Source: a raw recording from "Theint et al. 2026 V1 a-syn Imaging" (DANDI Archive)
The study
Lewy body dementias involve alpha-synuclein aggregates in cortical neurons and impaired visual perception. The authors inject primary visual cortex (V1) of Thy1-jRGECO1a mice with alpha-synuclein pre-formed fibrils, which seed aggregates, or a control solution, and image the awake mice through a cranial window over the following months.

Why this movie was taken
It is one of many recordings of spontaneous or grating-evoked activity. Here the awake, head-fixed mouse faces a black screen 6 months after injection, with no grating stimulus; the file does not say which injection it got. Two-photon imaging of upper-layer V1; jRGECO1a brightens in neurons and their processes when they fire and does not report aggregates. Left: fluorescence, fixed contrast. Right: the same field as dF/F against each pixel's 30th percentile in the clip, black 0% to white +122%, smoothed; faint flickering grain is photon noise. Four raw frames (10 Hz) are averaged per frame, 0.4 s apart; 150 frames, 0 to 59.6 s, an excerpt from the middle of a longer recording. 1.1 µm per pixel. Frames are rigidly aligned; motion in depth remains and bleaching is uncorrected. The view may be rotated or mirrored.

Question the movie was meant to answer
Which neurons and processes are spontaneously active in this field, how often, and are their events isolated or shared?

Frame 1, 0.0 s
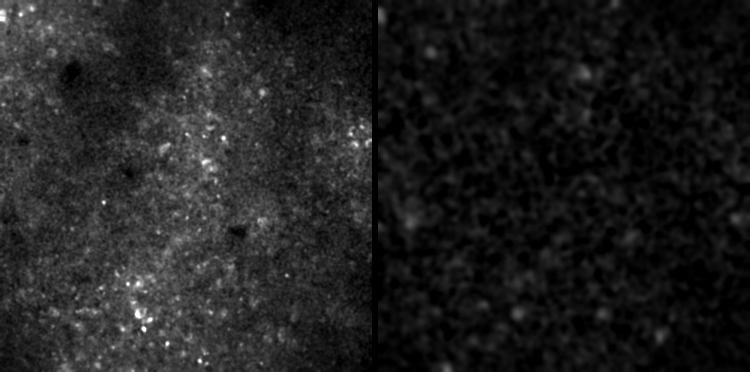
Upper-layer V1 is a dense mesh of pyramidal cell bodies, dendrites and axons, with interneurons, glia and capillaries among them. In Thy1-jRGECO1a mice, a subset of mainly excitatory neurons carries the sensor. When such a neuron spikes, voltage-gated channels admit calcium, the sensor brightens within tens of milliseconds, and the signal fades as calcium is cleared (half-decay 110 to 180 ms after visual responses in four Thy1 lines [PMC6181368]), so brief bursts should last only a frame or two here. With only a black screen in view, activity should come mostly from recurrent cortical and thalamic input, shaped by arousal and movement. The experiment asks whether seeded alpha-synuclein changes that activity, but this mouse's injection is unknown and aggregates are not visible.

At this moment no neuron fires strongly. A few soma-sized or smaller patches sit weakly above their own baseline, including one among the large puncta; these may be small or fading transients. The diffuse signal is also raised by about 5%, so weak input may be reaching many dendrites and axons at once. Resting fluorescence comes from diffuse neuropil with faint cell bodies. The compact bright puncta show little dF/F, so brightness there does not mean firing; they are probably sensor accumulated in lysosomes, as reported for these mouse lines [PMC6181368], or autofluorescent lipofuscin. Dark gaps are probably vessels, and broader dim areas may be shadows of surface vessels.

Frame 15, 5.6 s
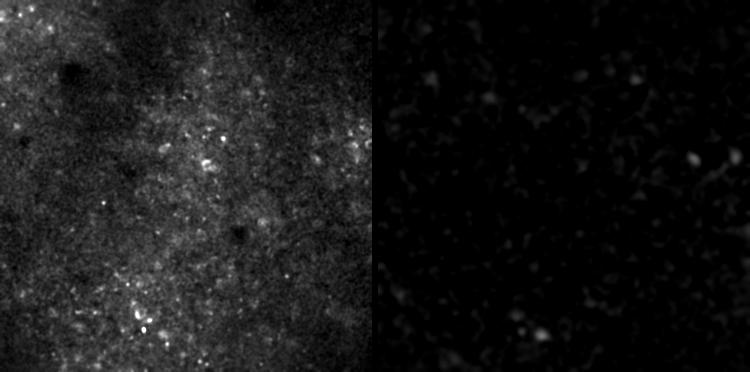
One neuron fires a strong, essentially private burst over the still-quiet network. A soma-sized body among the bright puncta is at baseline at 2.8 s, reaches the top of the dF/F scale by 3.6 s, stays there through 4.4 s, is about half as bright at 4.8 s and has nearly faded by 5.6 s. It fills in as a round body in the raw fluorescence too, so this is probably a pyramidal soma loaded with calcium by several spikes. A plateau of nearly a second, followed by a fall of about half in 0.4 s, points to spiking that continued until about 4.4 s rather than to slow calcium clearance.

The same spot was weakly raised at 0.0 s, so that patch was probably a smaller event in this cell. No comparably strong neighbour joins it, although two distant cells brighten moderately at 4.4 s. The neuropil is slightly higher at 3.6 s, and the resting pattern shifts as the burst begins, so the mouse may have moved; similar neuropil fluctuations occur without the burst. By 5.6 s, other small patches appear, including two near the far margin; these could be weak transients, though slight depth motion could also contribute.

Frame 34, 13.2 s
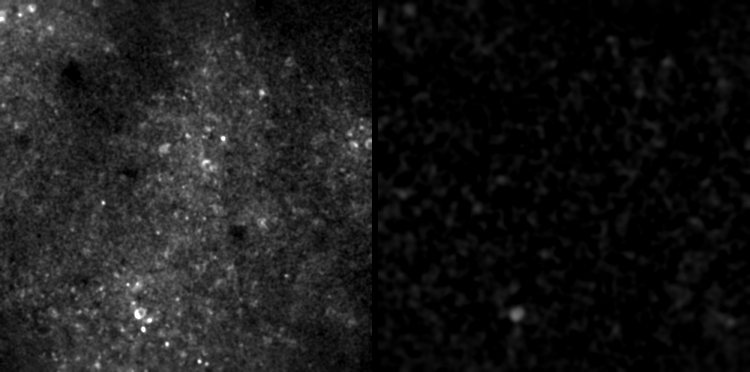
A small, partly shared event passes through the network, while one soma near the large puncta fires a series of short bursts on its own schedule. At 9.6 s a neuron near the lateral margin fires strongly, several distant cells brighten weakly and the neuropil around the strong cell rises. That neuron is brightest at 10.0 s and has largely faded by 10.8 s. Another, weakly active at 9.6 s, is now brighter with a close neighbour raised too, and all are near baseline by 12.0 s. Staggered peaks fit loosely coordinated recurrent input better than one synchronous volley; the neuropil rise probably reflects calcium in local dendrites and axons.

The soma near the puncta peaks weakly at 7.6 s, moderately at 8.8 s, weakly again near 10.8 s, most strongly at 12.0 s and once more at 13.2 s, falling well down between peaks. Its bright ring fits cytoplasmic sensor around a nucleus. It lies exactly where the 3.6 s burst was, so this is the same cell firing repeatedly. Since calcium is largely cleared between peaks, each is probably a separate short volley of spikes rather than one sustained response.

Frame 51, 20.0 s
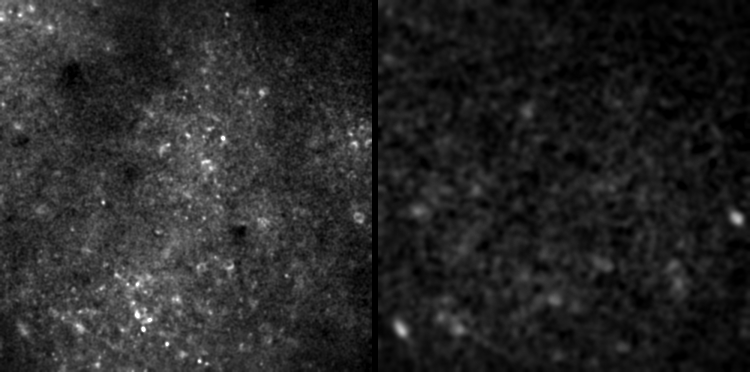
The network moves from isolated firing of single neurons to a broad, shared activation. A compact cell beside the lateral cluster of puncta, the same cell that fired at 9.6 s, fires modestly at 14.8 s and moderately at 15.6 s, is at baseline at 16.8 s, fires more strongly at 17.6 s and is quiet again by 18.8 s. These are separate bursts, the last of them clearly so. The ring-shaped soma near the large puncta is quiet at 14.4 s, weakly raised at 15.6 s and clearly active again at 18.8 s, which strengthens the case that it fires repeatedly.

By 20.0 s the neuropil has risen by roughly 10% across much of the field, two neurons near opposite margins are strongly active and several others weakly so. The dark vessel gaps brighten less than the neuropil around them, so the rise comes from the tissue and is not a uniform brightening. This fits common recurrent or arousal-linked input, with the diffuse part probably coming from many dendrites and axons. The repeatedly active soma is near baseline, so recruitment is selective. The resting pattern changes slightly, so a little depth motion, perhaps from the mouse moving, may contribute to some patches.

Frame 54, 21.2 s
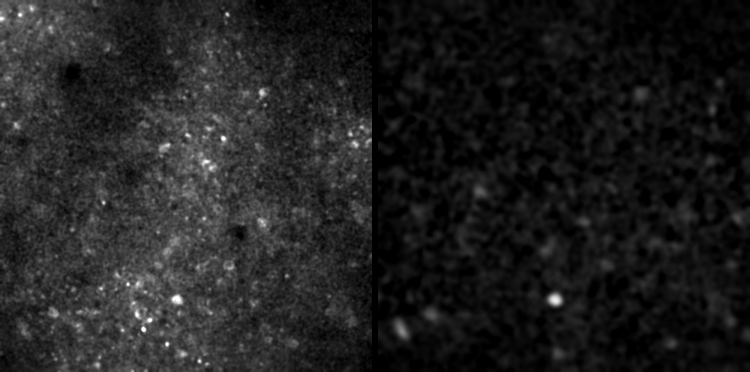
The shared activation breaks up, leaving one neuron in a strong, sustained burst. A soma just beside the large puncta, only weakly raised during the broad event at 20.0 s, jumps to near the top of the dF/F scale by 20.4 s, peaks at 20.8 s and is still bright at 21.2 s. It also appears as a filled, compact body in the raw fluorescence, while its surroundings change little, so depth motion is an unlikely cause. The fast rise and held signal suggest a train of spikes adding calcium faster than the cell can clear it.

The two neurons at opposite margins decay separately: one is still strong at 20.4 s and almost gone by 21.2 s, while the other fades more gradually. The neuropil falls by 20.4 s, rises modestly near the centre at 20.8 s alongside a few weakly active patches, then quiets. Shared input probably helped trigger this burst, but the cell's own excitability or local recurrent drive may be prolonging it.

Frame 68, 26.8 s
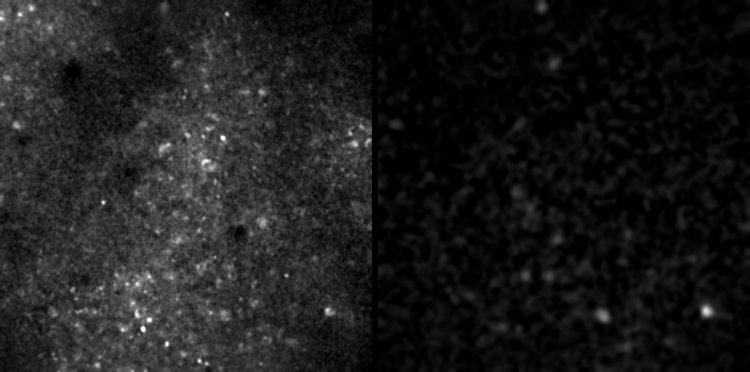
The soma beside the large puncta fires a second burst before falling silent; the network then quiets, and a new, loosely shared event recruits different neurons. The soma weakens by 21.6 s, climbs back to near the top of the dF/F scale by 22.4 s, is still clearly raised at 23.2 s and is near baseline by 24.0 s. The rebound means renewed spiking, not a slow tapering of one burst. At 22.4 s one marginal neuron from the earlier shared event rises again and a distant cell fires moderately, over quiet neuropil, so a little shared input may have helped.

At 24.8 s a cell toward the lateral margin fires at moderate strength, with the ring-shaped soma weakly raised. By 26.0 s roughly a dozen scattered somata or small processes are weakly to moderately active, with little neuropil rise, so this event is sparser than the one at 20.0 s. It strengthens at 26.4 s, when a central cell fires strongly for a single frame. By 26.8 s most have faded, one neuron is also fading from its 26.4 s peak, and another keeps growing into a compact bright body in raw fluorescence. Weak common drive may precede prolonged firing in a few cells, and the earlier burster is not recruited again.

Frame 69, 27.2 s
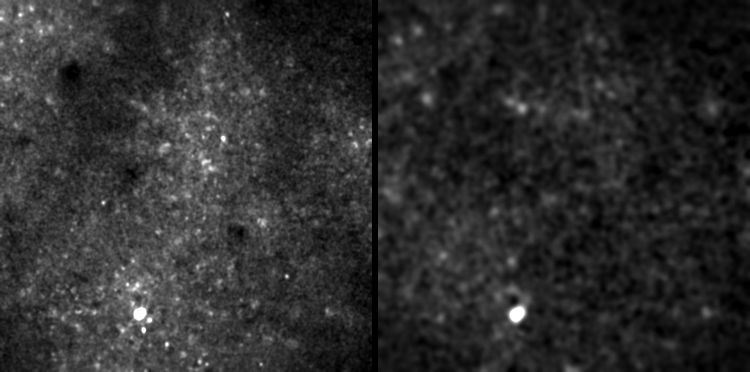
The ring-shaped soma among the large puncta fires what is probably a dense burst as the surrounding neuropil rises with it. Within 0.4 s it goes from near baseline to saturating the dF/F scale, and a full, soma-sized body appears in the raw fluorescence, far larger than the punctum at that spot. The intensity suggests several closely spaced spikes, with calcium entering faster than it is cleared. It sits exactly where the bursts at 3.6 and 12.0 s were, so the same cell is firing again.

Diffuse signal rises by about 15% over much of the field, with weak to moderate patches far away, as expected if many axons and dendrites share input. However, the resting pattern of bodies and puncta changes abruptly between 26.8 and 27.2 s, and a below-baseline spot sits beside the burst. The tissue has therefore probably shifted in depth, perhaps as the mouse moved, so the patches and part of the neuropil rise may not be purely neural. The burst itself is neural: the puncta touching this soma stay equally bright. The two neurons active at 26.8 s fall to about half, an ordinary decay for this sensor.

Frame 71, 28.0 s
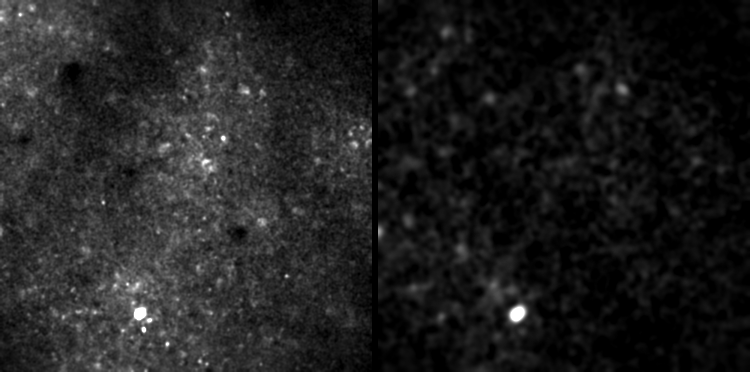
The ring-shaped soma keeps firing, or at least holds a heavy calcium load, while the network around it goes quiet. Its soma stays at the top of the dF/F scale for all three time points from 27.2 to 28.0 s, and the raw fluorescence also stays full. Since the display is saturated, a modest decline would be hidden, but a single brief volley should have faded visibly by now, so repeated spiking probably sustains the signal.

The diffuse neuropil signal falls at 27.6 s and is low by 28.0 s. The dark spot beside the burst is less obvious as the neuropil falls, but the resting pattern of bodies and puncta stays displaced from where it was at 26.8 s, so the tissue has probably not returned to its earlier depth. The puncta touching the bursting soma nevertheless keep their brightness, which makes motion an unlikely source of the burst. The neuropil falls although the displacement persists, so fading calcium probably explains much of the fall. A distant soma becomes weakly active at 27.6 s and remains so, while a pair of patches nearby fades; no strong partner joins the burst.

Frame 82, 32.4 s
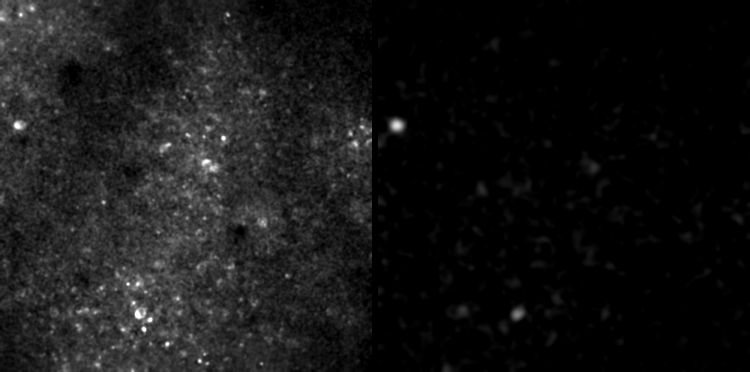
The ring-shaped soma finally ends its long burst, while other cells fire briefly on their own timing. It saturates the dF/F scale at every time point through 31.6 s, more than 4 s after onset, is a little lower at 32.0 s and falls to about half the scale by 32.4 s, leaving a ring in raw fluorescence that fits cytoplasm around a nucleus. Such a fall shows that calcium clearance works, so spiking probably continued until about 31.6 s. The field moves back toward its earlier depth as the burst ends, but the adjacent puncta hold steady throughout, so motion does not explain the burst.

A distant neuron stays weakly to moderately active from 28.0 to 31.6 s. At 30.4 s, a central neuron beside bright puncta fires strongly and another well away fires moderately; the second is gone by 30.8 s and the central one by 31.6 s. From 31.6 to 32.0 s several cells around the ring-shaped soma brighten weakly to moderately with the neuropil between them, a small local event as its burst ends. A new cell near the lateral margin starts firing at 32.0 s and is brighter by 32.4 s, when the neuropil is very low. Since the long burst recruits no lasting, widespread activity, it probably reflects that cell's own excitability or selective input; a link to alpha-synuclein cannot be judged here.

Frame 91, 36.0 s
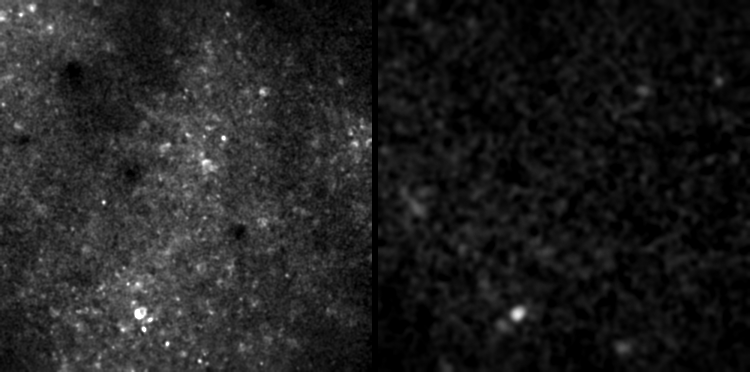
Activity passes from the cell near the lateral margin back to the former long burster, with a near-silent gap between. The lateral cell fires two bursts: its signal falls sharply by 32.8 s, saturates the dF/F scale at 33.6 s, is still strong at 34.4 s and is gone by 35.2 s. The partial fall and larger rebound point to renewed spiking rather than slow clearance. At 33.2 to 33.6 s a cell at the opposite margin, beside the lateral cluster of puncta, is also strongly active and the neuropil is slightly raised, so shared input may have helped start the second burst.

The long burster holds at about half the dF/F scale until 34.0 s, dipping at 32.8 s and recovering at 33.2 s, then reaches baseline by 34.8 s. A plateau with a rebound points to continued sparse spiking rather than a slow calcium tail. By 36.0 s its ring-shaped soma fires strongly again as diffuse signal rises across the field and a few distant patches brighten weakly. The network may be giving common drive to which this cell responds most; the resting pattern is little changed, so depth motion probably contributes little.

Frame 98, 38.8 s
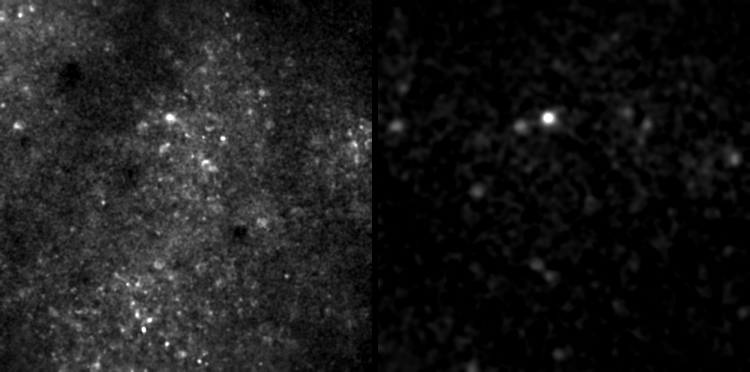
The former long burster fires only briefly this time, then activity passes through weakly active cells until a different neuron bursts. Its soma falls from strong at 36.0 s to a weak residue at 36.4 s and is near baseline by 36.8 s, so its earlier sustained firing is not its only mode. Diffuse signal rises by about 7% at 36.8 to 37.2 s with no strong soma, so many fine processes may share weak input. A cell toward the lateral margin strengthens to a modest peak at 36.8 s and is gone by 37.6 s. Another stays faintly raised from 36.4 to 38.8 s, which suggests sparse repeated spiking, or a small lasting change in depth.

By 38.8 s a neuron only modestly raised at 38.4 s saturates the dF/F scale and appears as a compact bright body in raw fluorescence, probably loaded by several closely spaced spikes. A neighbour about 35 µm away and several scattered cells are weakly raised while the neuropil stays low. This fits sparse common input with one dominant responder, or chance overlap. The resting pattern shifts from 37.2 s and stays shifted, so the tissue has probably settled at a slightly different depth, which may add some weak patches and part of the diffuse rise.

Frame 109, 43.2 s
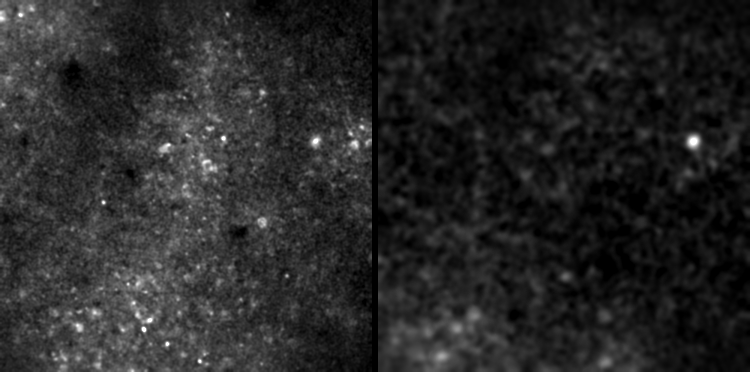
The network moves from scattered shared firing to a broader, regional activation in which one neuron dominates. The neuron that burst at 38.8 s is only weakly raised by 39.6 s, as expected of a brief volley cleared quickly, then fires moderately again at 40.4 s. From 40.0 s a marginal neuron and an elongated body among the large puncta fire strongly, and at 40.4 s a compact cell beside the lateral puncta does too, with several weaker ones. By 40.8 s these mostly fade while a different cell peaks, at 41.2 s a neuron at the opposite margin fires strongly for one frame, and by 41.6 s little remains, so recruitment is again loose and staggered.

At 43.2 s the lateral cell saturates the dF/F scale after starting to rise at 42.8 s, a separate burst since it was at or near baseline at 41.6 and 42.4 s. It is the cell that burst at 10.0, 15.6 and 17.6 s. The neuropil rises across the field, most strongly near a distant corner, by nearly 30%, where several soma-sized patches also brighten. This may reflect shared input to local dendrites and axons, but the resting pattern in that corner also changes, so depth motion probably contributes to the uneven rise.

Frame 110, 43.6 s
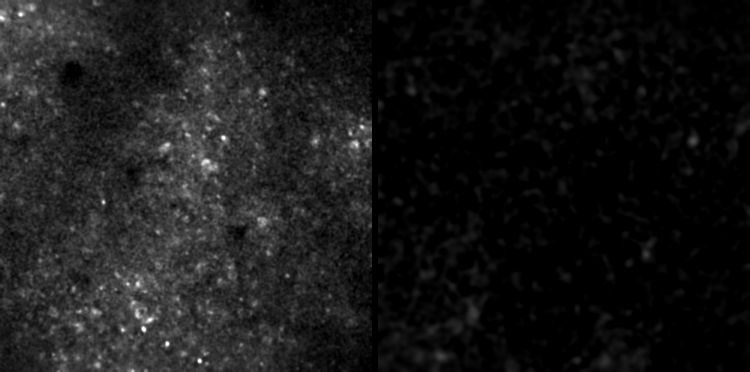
The shared activation collapses within 0.4 s, leaving the local network nearly silent. The dominant lateral cell drops from the top of the dF/F scale to a weak residue, and its compact body almost disappears from the raw fluorescence. The soma-sized patches and raised neuropil near the distant corner fall just as abruptly, with only faint traces remaining, and no other neuron takes over. A brief volley followed by calcium clearance would end this way, and the lack of a successor suggests the common drive was withdrawn.

The fall is not unusually steep for this cell: it lost a similar share of its signal within 0.4 s after its burst at 10.0 s, and most of it after the one at 17.6 s. The fall also fits the fast decay reported for the sensor in these mouse lines [PMC6181368]. Across the whole field the resting pattern changes no more than usual between 43.2 and 43.6 s. In the distant corner, however, the pattern was disturbed at 43.2 s and recovers now, so part of that regional rise and fall was probably depth motion, while the lateral cell's event is best explained by firing.

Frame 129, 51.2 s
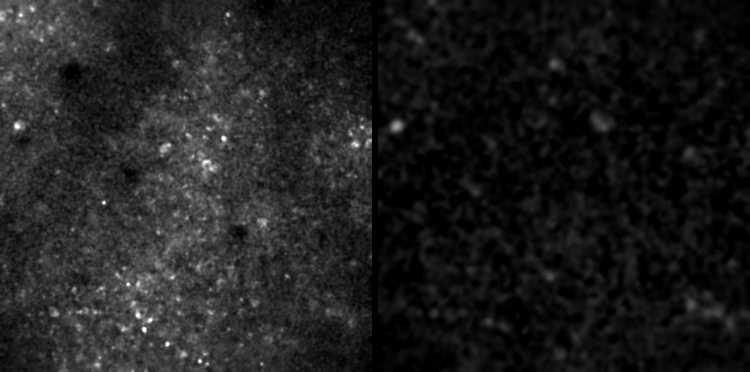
The network returns to sparse firing, with a few neurons taking turns. Near one margin, beside a small dark gap, the cell that burst at 32.4 to 34.4 s saturates the dF/F scale at 44.4 to 44.8 s as a compact bright body, while the neuropil stays very low, so this burst is largely private. It is still strong at 45.6 s and weak by 46.4 s, then fires a second strong burst at 47.6 s; it is silent at 48.8 and 50.0 s and moderately active again at 51.2 s. The slow first fall suggests tapering spikes, and the rebound renewed spiking. A second, more distant neuron is weakly active at 44.0 and 44.4 s and again from 47.2 to 48.0 s, close to both bursts, so the two may share input.

At 48.0 s the ring-shaped soma among the large puncta reaches the top of the scale, dips slightly at 48.8 s, returns at 49.2 s and is near baseline by 50.0 s, a burst of about 1.6 s. One distant cell fires moderately at 48.8 s and strongly at 49.2 s. At 50.0 s two cells near a far corner are modestly active, and by 50.4 s one fires strongly as several others across the field brighten. By 51.2 s scattered weak patches accompany a slight, diffuse neuropil rise, consistent with weak shared input, though small depth shifts could contribute.

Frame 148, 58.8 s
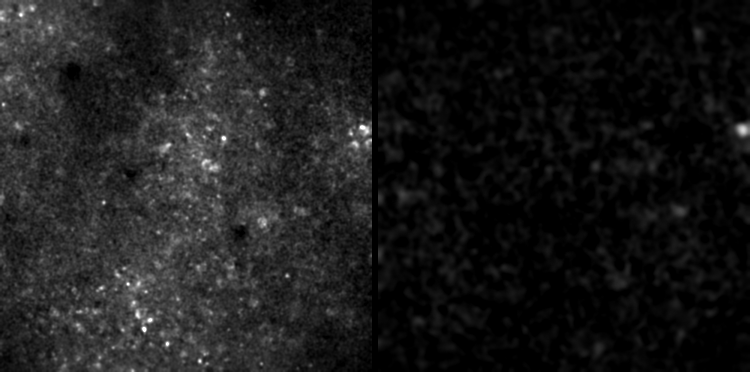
The network passes through a looser shared event in which some cells fire together more than once. At 52.4 s a neuron near one margin, which also fired at 41.2 s, saturates the dF/F scale, an elongated patch among the large puncta is moderately active, and several scattered somata brighten weakly. The marginal neuron is still strong at 53.6 s but at baseline by 55.2 s.

A pair of somata about 25 µm apart and a third cell farther away are raised together at 52.4 s, mostly fade, then rise again at 54.8 to 55.2 s. At 54.8 s the third cell is strongest, the elongated patch returns and several other cells near the large puncta join. By 56.4 s one of the pair is brighter, its partner has faded, a cell between them has joined, and two neighbours beside a distant dark gap fire together. Repeated co-activation suggests shared input or recurrent connections. The resting pattern barely changes at these times, so a recurring depth shift is less likely, but two events could still overlap by chance.

At 57.6 s the ring-shaped soma among the large puncta is modestly active. By 58.8 s a cell within the lateral cluster of puncta, the one active at 33.6 s, fires strongly over nearly silent neuropil, so firing is again largely private.

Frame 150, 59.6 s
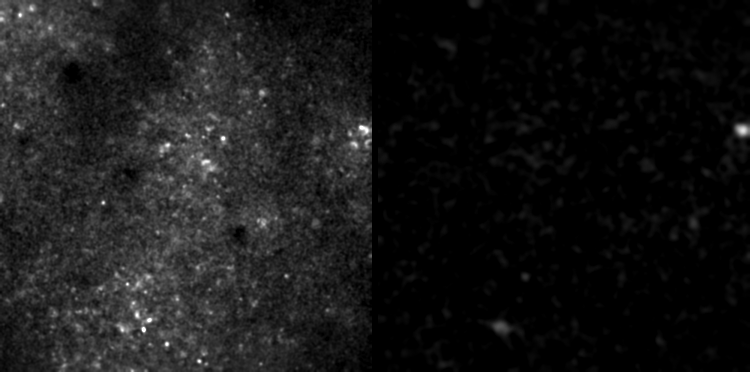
The lateral neuron in the puncta cluster fires again before its calcium has cleared, while the network around it stays nearly silent. Its signal falls to a moderate level by 59.2 s, then rebounds close to the top of the dF/F scale at 59.6 s. As with earlier double bursts, this dip and rebound point to renewed spiking rather than slow decay; the resting pattern is stable across these frames, so depth motion is an unlikely cause.

At 59.6 s the elongated body among the large puncta, active before at 26.4, 40.0, 52.4 and 54.8 s, is weakly to moderately active again and brightens in the raw fluorescence. Its tapered outline may include calcium in proximal dendrites. Only faint patches appear elsewhere and the neuropil stays low, so the two distant cells may overlap by chance or share weak input.

Over this minute, strong firing is mostly sparse and staggered, often repeated in the same few cells, with occasional broader, loosely shared events. Without the injection identity or a control, none of this can be attributed to alpha-synuclein.

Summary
In upper-layer V1, recurrent, thalamic and arousal-linked inputs keep neurons active even without a patterned stimulus. Spikes admit calcium, jRGECO1a brightens, and clearance returns the cell to baseline. Here the network stayed mostly quiet, with single somata bursting in turn. One ring-shaped soma among the large puncta fired throughout: it was weakly raised at 0.0 s, burst at 3.6, 8.8, 12.0 and 18.8 s, held saturating calcium from 27.2 to 31.6 s, and burst again at 36.0 and 48.0 to 49.2 s. A different nearby soma burst twice, peaking at 20.8 and 22.4 s. One marginal cell fired at 32.4, 33.6, 44.4, 47.6 and 51.2 s; a compact lateral cell fired at 10.0, 15.6, 17.6, 40.4 and 43.2 s. Another lateral cell fired at 33.6 and 58.8 s and refired at 59.6 s. Looser shared events came at 9.6, 20.0, 26.0 to 26.4, 32.0, 40.0, 52.4 and 54.8 s, some with raised neuropil. The tissue shifted at 27.2 s and stayed displaced until about 31 s, and one corner shifted at 43.2 s, so motion probably shaped some diffuse changes there.

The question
The movie answers this partly. The active elements are mostly scattered somata, roughly a dozen of them strong. Some burst once and others several times in the minute; the ring-shaped soma had at least eleven distinguishable episodes, and two lateral cells about five or more each. Strong events are mostly isolated: in 21 of 35 strong peaks no other cell was strong in the same frame. Several cells were sometimes weakly active together, but after subtracting local background the clustering was only slightly above that of time-shifted traces, and no single frame exceeded chance. The same test found clear joint events of 15 or 16 cells in spontaneous recordings from two other mice, so sharing among somata is weak in this field. Raised neuropil at 20.0 s is the best sign of common drive. Individual axons and dendrites are not resolved. Exact rates need unsaturated traces with motion in depth corrected. No alpha-synuclein effect can be inferred.

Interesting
1. The ring-shaped soma held saturating calcium for over 4 s, yet its other bursts were shorter, about a second or less at 3.6 and 36.0 s and 1.6 s at 48.0 s. The onset coincided with tissue movement, but adjacent puncta kept their brightness, so I am confident the signal is real. Sustained firing could come from intrinsic excitability, selective input or movement-linked arousal. A cell in another mouse's spontaneous recording stayed bright for about 3 s, so long plateaus are not unique to this field. Elsewhere, cortical fibril-seeded pathology raised spontaneous and whisking-linked activity [PMC8643497], but this mouse's injection is unknown. Cell-attached recording, running and pupil measurements, and post hoc phospho-synuclein staining with control-injected mice would test this.

2. A pair of somata and a third, more distant cell rose together at 52.4 and again at 54.8 to 55.2 s. Over the minute their traces correlate more than most time-shifted versions (r 0.2 to 0.5), and the tissue was stable at those times. They could belong to a small ensemble with shared input. My confidence is low to moderate, since the cells were picked because they fired together. Longer recordings would test this.

3. The compact puncta persist from 0.0 to 59.6 s, mostly without clear dF/F changes of their own. They are probably lysosomal sensor, which co-localizes with LAMP-1 in jRGECO1a neurons [PMC4846379], or lipofuscin; confidence is moderate. LAMP1 staining here and imaging of sensor-negative mice would separate these.

